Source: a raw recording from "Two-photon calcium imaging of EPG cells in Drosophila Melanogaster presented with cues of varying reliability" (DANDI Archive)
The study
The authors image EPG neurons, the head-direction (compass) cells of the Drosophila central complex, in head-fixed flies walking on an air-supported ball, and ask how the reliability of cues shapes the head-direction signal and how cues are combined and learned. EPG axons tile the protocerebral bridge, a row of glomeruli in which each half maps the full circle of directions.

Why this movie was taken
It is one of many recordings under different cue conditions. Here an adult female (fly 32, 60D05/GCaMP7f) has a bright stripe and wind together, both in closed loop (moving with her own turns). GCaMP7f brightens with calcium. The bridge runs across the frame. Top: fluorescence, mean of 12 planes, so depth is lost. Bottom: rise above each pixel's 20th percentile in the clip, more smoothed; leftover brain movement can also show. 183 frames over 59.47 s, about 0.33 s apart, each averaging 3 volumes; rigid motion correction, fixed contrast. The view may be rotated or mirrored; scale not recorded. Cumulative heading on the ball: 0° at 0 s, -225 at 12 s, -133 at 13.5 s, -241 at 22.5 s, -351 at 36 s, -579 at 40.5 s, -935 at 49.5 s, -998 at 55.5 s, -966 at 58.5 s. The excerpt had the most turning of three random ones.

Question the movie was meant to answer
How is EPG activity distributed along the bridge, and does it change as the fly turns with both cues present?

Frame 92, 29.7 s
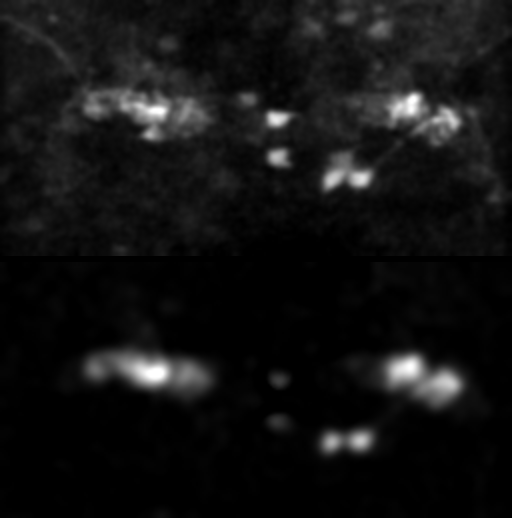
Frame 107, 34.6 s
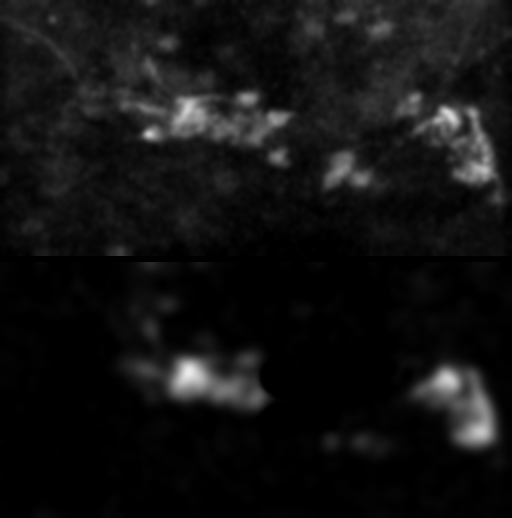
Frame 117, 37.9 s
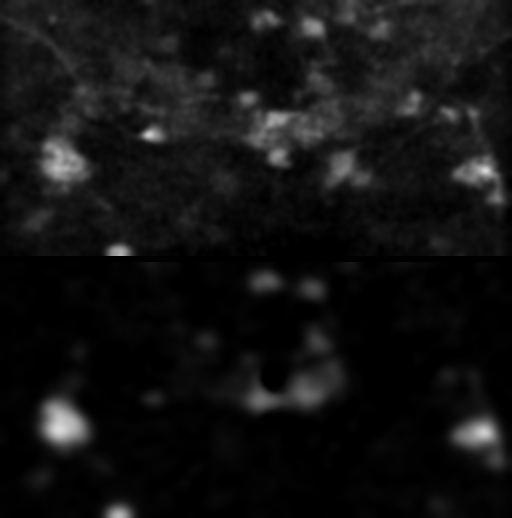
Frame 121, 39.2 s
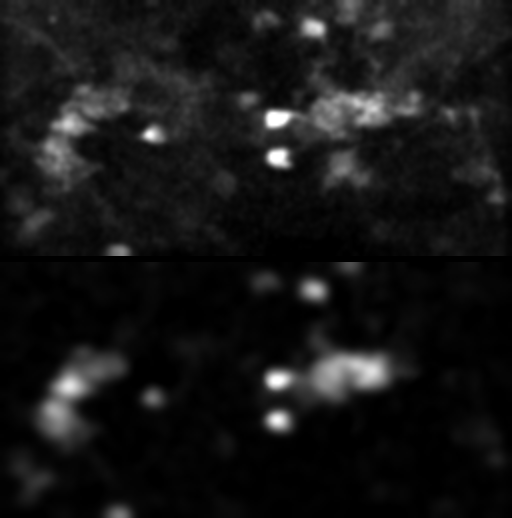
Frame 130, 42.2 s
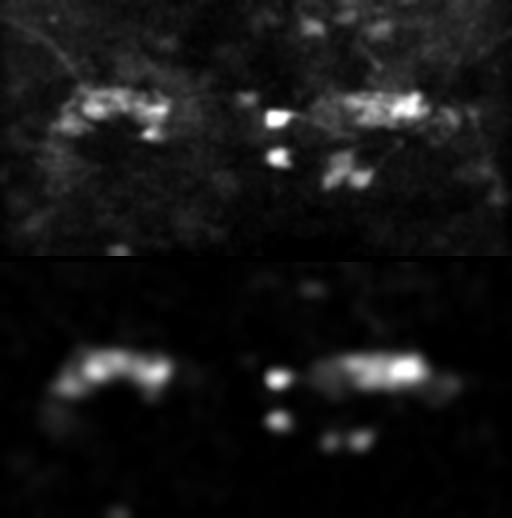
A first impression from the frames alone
The bump leaps at the same place in the map, once without any obvious deficit to make up. On all three negative passes the bump jumps forward at nearly the same glomeruli, by more than the sampled turn. The notes explain 42.8 and 54.2 s as catching up after lag in fast turns. At about 32.0 s, however, heading hardly changed (-276° at 30 s, -280° at 31.5 s) and no fast turn came before it. The bump ends up ahead of heading, before heading reaches -314° at 33 s. The leap may therefore belong to the map rather than to error correction: directions could be unevenly spaced across glomeruli, or the cue could be poorly seen in one sector. The 32.0 s step could also be a brief lead of the bump over the turn. These are inferences.

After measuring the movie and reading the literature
Compass bump moves unevenly; one reported leap vanishes
In one walking fly the brain's compass signal moved further than the fly's turn in one range of directions and less in the opposite range; two of three reported leaps are real, but the third, the one that seemed to have no error to correct, was the signal swinging back and then moving about as far as the fly turned.

EPG neurons keep one bump of activity, copied in each half of the bridge, that should rotate one for one with the fly. The first reader saw it leap at the same place on three passes, once (32 s) with no error to make up, and suggested that the leap belongs to the map.

What cannot be settled comes first. Heading is given only every 1.5 s, cue azimuth is unknown, and none of four other movies opened confirms the effect; most lack full turns or good tracking. This is one fly and 2.7 turns.

Two of three leaps are real: 46-50 deg in one frame at 42.2-42.5 and 53.6-53.9 s, within intervals where the bump moved 85 and 80 deg for 41 deg of heading, the largest excesses of 38. The third is not. At 30.1-31.0 s the bump swung back 40 deg, then returned at ordinary speed. At heading samples it moved +8 for +4 deg, then +40 for +34. An unsampled turn back and forth probably explains the swing; that is inferred.

Nor is the place special in a strict sense. Only 3 of 10 forward crossings of the bridge phase in question hold a large step; backward crossings and other phases have them too. Clustering is significant in one phase metric and not the other.

The broader idea fares better. The offset varies with heading by about 26 deg either way, beyond drift (p=0.0002). It predicts held-out blocks (23.4 to 15.0 deg), survives different assumed bump widths, and has similar form on 3 of 3 passes, two of them with few samples. Part is coordinate: equalising bump width shrinks it from 33 to 23.5 deg, and projecting 12 planes may add more. The authors' phase, taken along the horizontal axis, would share this.

A static map is not enough: at equal headings the bump trailed more in passes 2 and 3 than in pass 1. Both leaps began from a deficit, which fits catch-up. But four other deficit intervals in the sector gave no large excess, and drift fits as well as a slow lag (13.3 v 13.0 deg). Catch-up is plausible, not shown.

The source paper, in passages read, pools offsets over headings. The nearest result opened, PMC5328262, concerns landmark spacing remapped onto the ring. What is left is a modest sector-specific warp in one fly. The full trial with 50 Hz yaw and several cue offsets would decide.

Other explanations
1. Static uneven map alone: about 15%. For: repeatable warp. Against: it leaves +22 deg at 43.5 s and -33 at 52.5 s; the bump differs between passes at the same heading; no leap at 32 s.
2. Measurement geometry (unequal glomeruli, depth lost in projection): surely contributes; about 20% that it is the whole warp. For: amplitude falls from 33 to 23.5 deg when bump width is equalised. Against: the warp survives and both halves agree. The latent metric itself assumes constant bump width.
3. Lag or error correction alone: about 5%. Lag-only 21.7 v constant 23.4 deg; the bump stayed behind for 3-4 s of near-stillness at 49.5-53.3 s.
4. Warp plus drift, the leaps being unsampled fast turns or chance: about 25%; not separable from catch-up with 1.5 s heading. Unsampled turns cannot explain the 1.5 s excesses, but can explain speed within a frame.
5. Poor cue visibility in one sector: not testable, heading zero is the clip start.
6. Bump leading the turn at 32 s: not supported; best lag is about +0.2 s, but a lead under 1 s cannot be excluded.
7. Image motion: unlikely; both halves step together.

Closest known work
Nearest: PMC5328262 (opened, passages), a model of Seelig and Jayaraman 2015 in which a 270 deg visual world maps onto the full ring, so landmarks are remapped in offset and spacing by plasticity. Same: bump gain relative to cue angle need not be 1. Differs: remapping imposed by the arena, not a sector-specific warp. Left as new: a warp with stretched and compressed sectors in one fly with both cues, seen over 2.7 turns.
PMC9286743 (opened, passages): ring-attractor model with discrete attractors and integration impaired by uneven connectivity; velocity gain, not a heading map.
PMC5440168 (opened, passages): E-PG bump tracks turns, with low-frequency shifts between bump and heading; no glomerulus dependence in passages read.
PMC11349202 (opened, passages): model with ring-neuron fields unevenly spread over the visual field, a possible cause of a warp.
PMC9729112 (opened, passages): nothing on an uneven map in passages read.
PMC12724720 (opened): no match to my terms.
Seelig and Jayaraman 2015 was not found or read.

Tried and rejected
Leap at 32 s as map evidence: rejected. My first statement that leaps need steep map plus deficit: weakened, since only 2 of 6 deficit intervals leapt and drift fits as well as lag. Lag-only model: insufficient. Heading velocity at sample times: R2 0.02. Leaps confined to fixed glomeruli: only with PVA phase and in a minority of crossings. Second-harmonic warp: little gain in latent phase (13.5 to 12.5), more in PVA (16.2 to 13.6), suggesting some bridge geometry. Replication in other flies: no usable multi-turn data.

Could processing produce it? Projection of 12 planes and unequal glomeruli can produce part of the warp. Averaging 3 volumes (0.33 s) can make a fast sweep look like a jump but not produce a 1.5 s excess. Heading given every 1.5 s produced the apparent unexplained leap at 32 s. The excerpt was chosen for most turning, so passes and fast turns are over-represented.

